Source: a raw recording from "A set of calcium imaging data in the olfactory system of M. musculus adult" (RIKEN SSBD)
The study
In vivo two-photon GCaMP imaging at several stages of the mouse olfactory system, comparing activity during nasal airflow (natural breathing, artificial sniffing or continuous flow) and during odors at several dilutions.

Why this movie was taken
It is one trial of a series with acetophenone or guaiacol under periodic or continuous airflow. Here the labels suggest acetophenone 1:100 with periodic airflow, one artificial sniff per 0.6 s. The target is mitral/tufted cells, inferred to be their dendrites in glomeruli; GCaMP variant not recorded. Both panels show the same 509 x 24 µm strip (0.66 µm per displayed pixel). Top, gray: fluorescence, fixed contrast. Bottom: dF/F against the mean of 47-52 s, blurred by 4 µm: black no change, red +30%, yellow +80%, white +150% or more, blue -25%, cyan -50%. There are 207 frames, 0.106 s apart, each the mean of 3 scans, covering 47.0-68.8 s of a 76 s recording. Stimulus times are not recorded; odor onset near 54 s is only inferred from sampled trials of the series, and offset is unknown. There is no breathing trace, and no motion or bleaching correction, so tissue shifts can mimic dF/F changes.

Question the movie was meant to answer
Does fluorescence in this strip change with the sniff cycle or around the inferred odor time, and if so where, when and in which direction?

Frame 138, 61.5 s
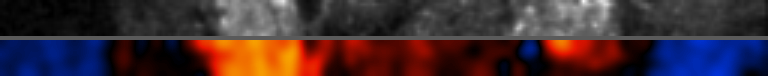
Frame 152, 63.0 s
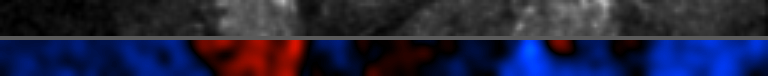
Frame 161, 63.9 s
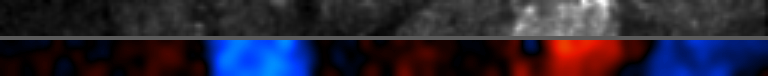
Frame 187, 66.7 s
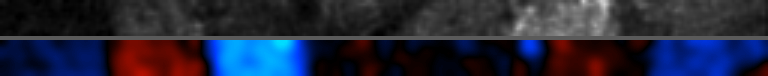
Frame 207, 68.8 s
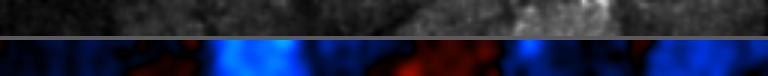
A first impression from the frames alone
Post-odor depression confined to one glomerulus, while equally early-recruited adjoining tissue regains its airflow rhythm. Frames: the paler glomerulus falls below its mean at about 63.1-63.2 s, reaches about -30% by 63.7 s, deepens to about -40% by 66 s and stays low to the end with almost no sniff swing. The low area stops sharply at the glomerular borders. The adjoining tissue, excited by about 95% at onset, still swings to +15-20%. Knowledge: sensory neurons adapt, and GABA-B/D2 presynaptic inhibition or mitral/tufted afterhyperpolarisation can outlast an odor. Inference: the after-state follows receptor identity or sustained drive, not odor excitation as such. It also deepens for 2-3 s after excitation ends, which simple calcium decay would not do.

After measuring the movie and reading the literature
Most strongly odor-driven glomeruli go quiet afterwards
In one strip of mouse olfactory bulb, every one of eight strong odor responses (two glomeruli, six trials) was followed by at least four seconds below the resting signal, while more weakly excited tissue alongside mostly returned to normal and one further region went quiet without a strong response.

Limits first: no blank-odor trial, axon or glutamate signal, drug, reference channel or z-stack is available, so the cause is untested. The counts come from seven regions of one strip, apparently one animal, in six trials.

In odor-free air several glomeruli brighten with each artificial sniff. The first reader saw one strongly excited, paler glomerulus sink below its resting level after odor and stop following the sniffs, while excited tissue beside it resumed its rhythm. The drop is real: -30% by 63.7 s and -35% on average from 64.5 s, with a tenth of its former sniff swing. It stops at the border, and repeats in 6 of 6 movies, with 36 of 36 later sniff cycles below every cycle before odor. Tissue shift is at most 0.2 pixel and unresponsive gap tissue is flat. Scan averaging and blur cannot make such a drop.

Three parts of the claim fail. The drop is not confined: far-right tissue is low too, in 6 of 6 movies. The slow deepening is the ordinary 0.35 s decay of late sniff responses, probably to residual odor. And the neighbor was recruited as early but not as strongly: +61% against +101% on the displayed scale during odor; equality appears only through display clipping or offset subtraction.

What remains is a graded rule. All 8 of 8 responses of +66% or more, six in the paler glomerulus and two in the bright one after guaiacol, were followed by a lasting drop. Of six responses between +41 and +61%, one was, slightly. The bright glomerulus is not low after acetophenone, which does not excite it (0 of 4). I earlier found no relation using gray percentages; that result depended on offset and I withdraw it.

The best inference is that strongly driven sensory neurons adapt and withdraw tonic and airflow drive. Inhibition after mitral/tufted excitation would look alike. The counterexample is the far-right tissue, low after average odor responses of only -11 to +12%; in periodic acetophenone it was already suppressed during odor, its fine structure is less stable, and under continuous flow the drop is 4-5%.

The nearest paper opened, PMC4585128, reports depressed glomerular responses after 30 s odor, from sensory adaptation. What is left as new is modest: a loss of resting level and, under periodic flow, airflow rhythm after about six seconds of odor. The likely source, Iwata 2017, could not be read and may plot these traces.

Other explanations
1. Mitral/tufted afterhyperpolarisation or recurrent inhibition after strong dendritic excitation, 0.22. For: same graded relation. Against: far-right tissue drops without strong average excitation. Not separable from adaptation here.
2. Presynaptic GABA-B/D2 inhibition of terminals, 0.13. For: stays within glomerular borders. Must last over 5 s; untested.
3. Residual odor acting as antagonist, or lateral inhibition, 0.07 for the paler glomerulus. For: acetophenone lowers bright and far-right tissue during odor. Against: residual odor seems to excite the paler glomerulus at 61-63 s. More plausible for the far-right tissue.
4. Drift, focus, bleaching or display, 0.03 for the paler glomerulus. Against: shift 0.2 px or less, flat neighbors, 6 of 6 repeats, odor-dependent sign in the bright glomerulus.
First reader's receptor identity, 'not odor excitation as such': not established; the bright glomerulus follows the odor's effect, and the neighbor was less strongly driven on the displayed scale.

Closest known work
PMC4585128 (opened), nearest: after 30 s odor, mouse glomerular odor responses fall to about 70% at 1 min and recover by 6 min, attributed to sensory-neuron adaptation because nerve-evoked responses are spared. Same: post-odor depression of glomerular calcium. Differs: tests later odor responses after 30 s exposure. Left as new: resting level and airflow rhythm falling after about 6 s of odor, seen in one strip.
PMC8474650 (opened): bulb contributes to mitral/tufted adaptation; recovery undetermined. Repeated odor pulses, not an after-state below baseline.
PMC8059884 (opened): suppressive mitral/tufted signals often accompany glutamate below baseline, possibly by OSN adaptation; window ends 500 ms after odor.
PMC13116878 (opened): airflow-dependent basal activity per glomerulus; no seconds-scale odor aftermath in passages read.
PMC3578271 (opened): OFF and inhibited juxtaglomerular cells, not dendritic undershoot.
PMC3610170, PMC4672005, PMC6597857, PMC7378796, PMC8127944, PMC8275716, PMC8369031, PMC7335155 (opened by keyword): adaptation, sniff locking or suppression; passages shown do not report it.
PMC3761593 (Patterson 2013) and PMC6666444 (Lecoq 2009): closest leads by title, not in the open collection, unread.

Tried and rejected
Only-one-glomerulus claim: rejected (far-right tissue, 6 of 6). Slow-deepening argument: rejected, tau 0.35 s. My own earlier statement that odor response does not predict the after-state (42 region-trials, gray percentages, rho -0.14, p 0.39): withdrawn, because it depends on offset. With panel percentages rho is -0.38 (p 0.014), in absolute units -0.43 (p 0.005), without far-right tissue -0.53. Drift, focus, bleaching: negative for the paler glomerulus. Averaging of 3 scans smooths time over 0.1 s and the 4 um blur softens borders; neither can create a drop of several seconds seen also in the less smoothed gray panel, but clipping at 150% and the offset did create the apparent equality of the two excitations. The 47-68.8 s excerpt hides recovery. Sniff ratio under continuous flow: uninformative.

